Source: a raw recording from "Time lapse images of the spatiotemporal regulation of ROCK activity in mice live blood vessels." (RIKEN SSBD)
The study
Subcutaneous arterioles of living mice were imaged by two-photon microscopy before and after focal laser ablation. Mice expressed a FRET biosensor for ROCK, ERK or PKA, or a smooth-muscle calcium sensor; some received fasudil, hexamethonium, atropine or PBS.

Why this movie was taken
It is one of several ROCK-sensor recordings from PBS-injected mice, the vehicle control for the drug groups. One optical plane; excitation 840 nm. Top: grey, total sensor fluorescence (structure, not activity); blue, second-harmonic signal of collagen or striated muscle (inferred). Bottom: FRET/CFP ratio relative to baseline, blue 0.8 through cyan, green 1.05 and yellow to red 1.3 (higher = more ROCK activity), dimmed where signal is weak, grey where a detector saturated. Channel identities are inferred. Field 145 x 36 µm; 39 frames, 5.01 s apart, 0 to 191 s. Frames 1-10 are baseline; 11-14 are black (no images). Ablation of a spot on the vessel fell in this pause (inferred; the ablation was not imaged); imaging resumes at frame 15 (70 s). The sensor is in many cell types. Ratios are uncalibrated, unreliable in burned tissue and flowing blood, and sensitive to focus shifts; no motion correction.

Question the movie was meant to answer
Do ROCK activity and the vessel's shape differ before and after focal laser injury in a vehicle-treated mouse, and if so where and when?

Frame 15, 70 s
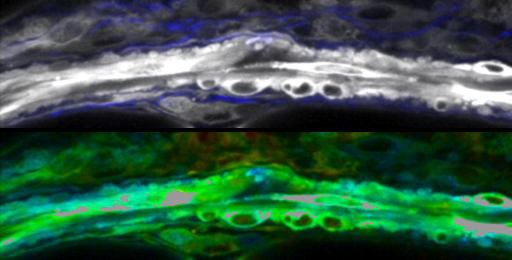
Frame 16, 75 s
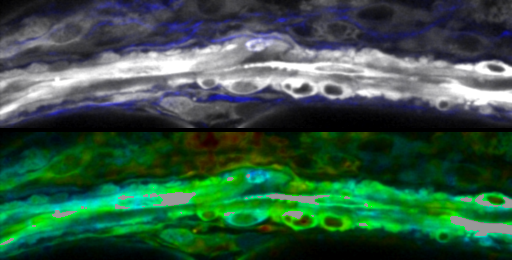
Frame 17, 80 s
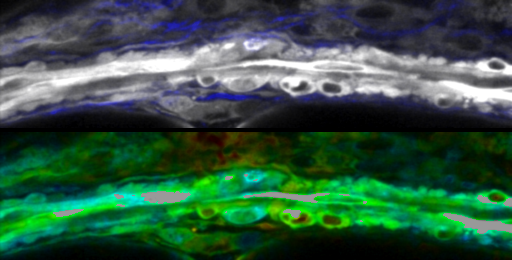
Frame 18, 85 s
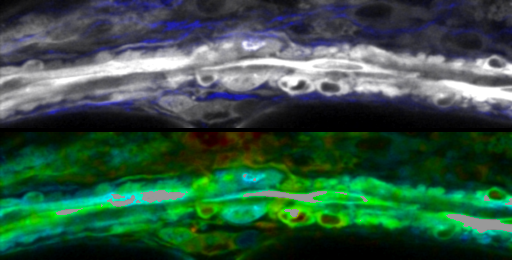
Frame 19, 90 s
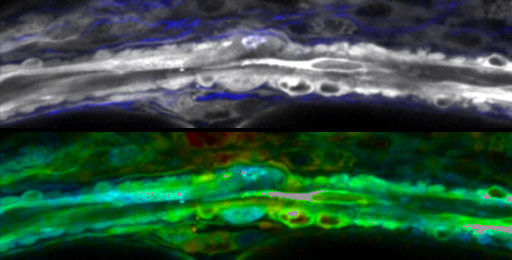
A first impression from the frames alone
A lining cell lies in mid-lumen with clear lumen on both sides, then becomes beaded and disappears as streaks return. Seen: at 70-90 s a bright cell with a lens-shaped nucleus lies along the slit. At 96 s dark lumen is visible on both sides of it, its tail is beaded, by 106 s only speckles remain, and by 111 s almost nothing. The notes favour a moving section. Two biological readings remain: a lengthwise endothelial fold projecting inward as muscle shortens the circumference, which smooths out on dilation, or an endothelial cell detaching and breaking up as flow resumes. Lining is known to fold in constricted vessels; detachment is a guess. Its readable part was warming before it vanished, so its fate decides whether that reading came from a living cell.

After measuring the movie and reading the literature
A vessel-lining cell fades from the optical slice
As one squeezed small artery reopened after a laser wound, a single lining cell that seemed to float in the channel and crumble in fact stayed in one place and faded, most likely because it sat on the vessel's unseen roof or floor and left the imaged slice, although no depth images exist to prove it.

The decisive test is missing: no depth was recorded, so where this cell sat and where it went are inferred. Everything below concerns one cell in one event.

When the arteriole reopened after the laser wound, a spindle-shaped lining cell seemed stranded in the lumen and seemed to crumble. The cell is real: it lies along the slit at 70-90 s, and at 96 s dark lumen flanks it and its edges are beaded. Its reported fate is partly wrong. It was not nearly gone by 111 s: its contrast against the gap below stays above baseline to about 131 s, although the last frames are weak.

It did not travel. In a window clear of the walls, the best shift is 0-1 pixel in 9 of 9 intervals, with correlation 0.69-0.93 against a null maximum of 0.51. Ten of 12 beads at 101 s are still in place at 106 s and five at 111 s; later matches are near chance. Fading goes with widening: the adjacent lumen grows from 7.7 to 12.5 µm while the cell loses 87% of its brightness, and haze in the rest of the slit fades too, only sooner.

The simplest account is an attached endothelial cell on the roof or floor that bulges into the plane while the lumen is narrow and leaves it on dilation. The single optical plane could produce the whole disappearance. Display clipping affects only the early frames, and spatial smoothing does not create fixed beads, though it may alter their size.

Some results count against a tidy version. Tissue outside the vessel also changes plane: its correlation with baseline is lower at 90 s than at 136 s, so dilation and depth shift cannot be separated. Left flank haze lasts as long as the cell. Of five other movies, only one (200707_02) has a comparable cell-shaped island, and a ridge set there jumps 7-9 pixels in two of eight intervals. Movie 200616_05 has bands but no resolved cell; 190209_1a reopens without an island; two were unusable.

Detachment is unlikely, about 7%. Attached blebbing or shedding remains possible: 190209_1a shows beads fixed to the wall after reopening, and five-second sampling misses fast loss. Fold and bulging nucleus cannot be told apart.

The cell's warm ratio at 96-101 s is brief and coincides with the plane change, so it gives no reliable ROCK course. The probable source paper could not be read. The nearest opened paper describes arterial luminal wrinkles, and grafts whose wrinkles flatten with distension. What remains is one live example and a warning against reading disappearance as cell loss.

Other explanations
1. Attached, with real blebbing or shedding of small pieces while leaving the plane: 17%. For: beads well above the streaks of unaffected frames; 190209_1a shows bright beads on the lumen side of the wall after reopening (1 of 5 other movies); bright bodies in the lumen by the wound in 200616_05. Against: beads seen here fade in place to frame 23. Untested: loss faster than 5 s.
2. Plane leaves the cell mainly by tissue or focus shift: 12%. For: extravascular decorrelation above. Against: lumen widening is itself clear, and tissue decorrelates gradually (0.93-0.96 for frames 19-20) while the flank loses 64% in that interval.
3. Cell detaches and breaks up in flow: 7%. For: beading, lumen on both sides, timing with flow. Against: no shift in 9 of 9 intervals, 10 of 12 beads held in place to the next frame. No fragment train was found, but this search was weak. One small blob at left in frame 22 is unexplained.
4. Lodged blood cell or platelet clump: 3%. Against: long nucleated spindle continuous with the lining at frame 15.
5. Bleaching: 1%; walls stay bright.

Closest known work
Nearest opened: PMC7487362 (passages). Same: pig carotid has a wrinkled luminal surface lined by endothelium, and wrinkled grafts flatten with distension. Differs: fixed large artery and silicone grafts, no live single cell. PMC13578819 (passages): live two-photon imaging with a ROCK sensor; a wrinkled collapsed vas deferens lumen opens and unfolds; differs in organ and tissue. PMC12428398 mentions longitudinal folds of the elastic lamina in internal mammary artery, no dynamics. PMC3554626 mentions folds of the lamina only as areas to avoid. PMC9481242 and PMC4188025, live arteriole constriction: nothing on endothelial ridges in passages read. Left as new: at most one live example in a mouse arteriole of a lining cell crossing the plane during reopening, with one similar movie; no new mechanism.

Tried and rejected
A check's correlation window touched the wall and inflated r; replaced in a check. Whole-box brightness z is shared with haze; replaced by contrast against the gap. The streak counter is weak because counts are small and it also picks up the static outline; it is no longer used as evidence. Ratio: nucleus-region hue 131 degrees (f18), 112 (f19), 90-93 (f20-21), 115-121 (f22-24); lower lining at the same x 100-108 over f17-24. The warm reading at f20-21 is warmer than the neighbouring wall, brief, and coincides with the plane change and then with dim lumen mixing in, so it is not a usable ROCK time course and does not show whether the cell was alive. First script failed on a missing module.

